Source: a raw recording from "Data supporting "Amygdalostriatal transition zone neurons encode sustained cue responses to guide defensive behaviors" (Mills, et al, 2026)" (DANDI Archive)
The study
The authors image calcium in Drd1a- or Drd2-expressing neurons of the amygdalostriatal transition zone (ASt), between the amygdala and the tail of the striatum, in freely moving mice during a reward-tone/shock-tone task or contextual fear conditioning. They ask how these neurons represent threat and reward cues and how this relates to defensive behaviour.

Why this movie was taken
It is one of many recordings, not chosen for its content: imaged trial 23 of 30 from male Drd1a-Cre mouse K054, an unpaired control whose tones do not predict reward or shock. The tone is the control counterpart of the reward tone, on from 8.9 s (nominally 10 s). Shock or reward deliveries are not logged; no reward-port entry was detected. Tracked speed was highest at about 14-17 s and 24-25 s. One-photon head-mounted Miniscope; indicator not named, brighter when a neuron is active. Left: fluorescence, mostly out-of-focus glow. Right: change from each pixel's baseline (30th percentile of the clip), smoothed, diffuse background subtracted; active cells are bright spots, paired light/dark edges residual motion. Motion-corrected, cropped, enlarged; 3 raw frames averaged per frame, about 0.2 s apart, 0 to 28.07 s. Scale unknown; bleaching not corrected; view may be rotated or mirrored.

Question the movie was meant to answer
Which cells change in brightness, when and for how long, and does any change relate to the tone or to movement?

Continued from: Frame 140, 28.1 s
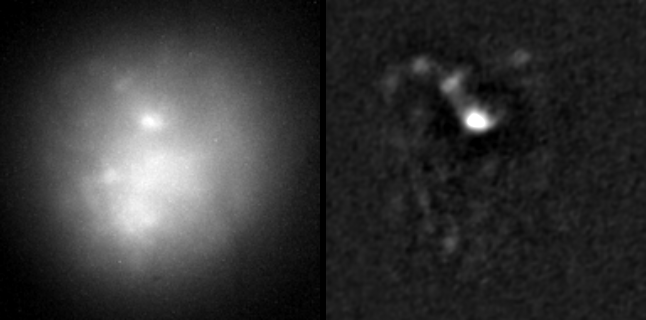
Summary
The movie follows calcium in Drd1a-expressing ASt neurons, where spiking admits calcium and the signal fades as it is cleared. Activity was sparse, staggered and repeatedly involved the same few cells. The main cell was the brightest at 0 s, dimmed continuously to a floor by about 12 s, rose steeply from 15.1 s, peaked at 16.6 s and declined through 22.4 s, then rose again from about 25.2 s to a larger peak near 27.1 s. The upper neuron, probably raised at 0 s, fired at about 3.4-8 s and again from 23.0 s; its second signal was elongated, and the outer part rose first, from 22.4 s, so a second overlapping cell probably contributes. A third neuron, below the pair, fired briefly at 3.2 s and again at 16.4 s. A fourth fired once at 0.6-3 s. Small shifts of the tissue, about a tenth of a soma width at most, account for most paired light and dark patches; dense-region glow at 18-22.8 s followed such a shift and a change in sharpness.

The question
Partly answered. Clear changes: main cell (0 s; 15.1-22.4 s; 25.2 s to the end), upper neuron (0 s; 3.4-8 s; 23.0 s to the end, fading), third neuron (3.2-7.5 s; 16.4-20 s), fourth (0.6-3 s). Compare 1.4, 4.0, 11.5, 16.8, 23.8 and 28.1 s. Dense-region sources are uncertain. No cell rose at tone onset or nominal offset, and the main cell's decline did not steepen at onset; a delayed effect on its 15.1 s burst remains possible. Movement is a plausible influence, not a demonstrated one. The main and third cells rose during the first movement period, the upper neuron as the second began, and the main cell again as it declined. But this movement was modest (about 30 camera pixels/s, against several hundred in a companion control, if the cameras are comparable), and the upper and third cells also fired near 3-4 s with hardly any. In dorsolateral striatum, only about a quarter of imaged neurons were modulated at self-initiated movement onset, and individual cells responded unreliably (PMC11057506), so one trial without logged outcomes cannot settle either link.

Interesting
1. The main cell looked dark from about 7.3 to 15 s, including the first six seconds of tone. It is most simply the quiet end of a decline under way since 0 s, darkened by a percentile baseline that a frequently active cell raises. Fairly sure there was no change at onset; inhibition is not excluded. Test: align all 30 trials to the tone, using a fixed baseline.

2. The third neuron and the upper neuron fired within about half a second of each other at 3-4 s, but apart later: the third about a second after the main cell's rise at 15.1 s, the upper about two seconds before its rise at 25.2 s. They may share some input without a fixed order. Fairly sure of the matching positions, low confidence in coordination. Test: extract demixed traces, compare lags with shuffled data across trials, and use two-photon imaging to separate the overlapping sources.

3. The main cell's first burst took about 3.4 s to halve, measured from its quiet floor, against 1.4-2 s in the other cells, so the indicator alone probably does not set the long decay. Tapering spikes or slower clearance of a larger calcium load could do it. Moderate confidence. Test: identify the indicator and record spikes simultaneously.

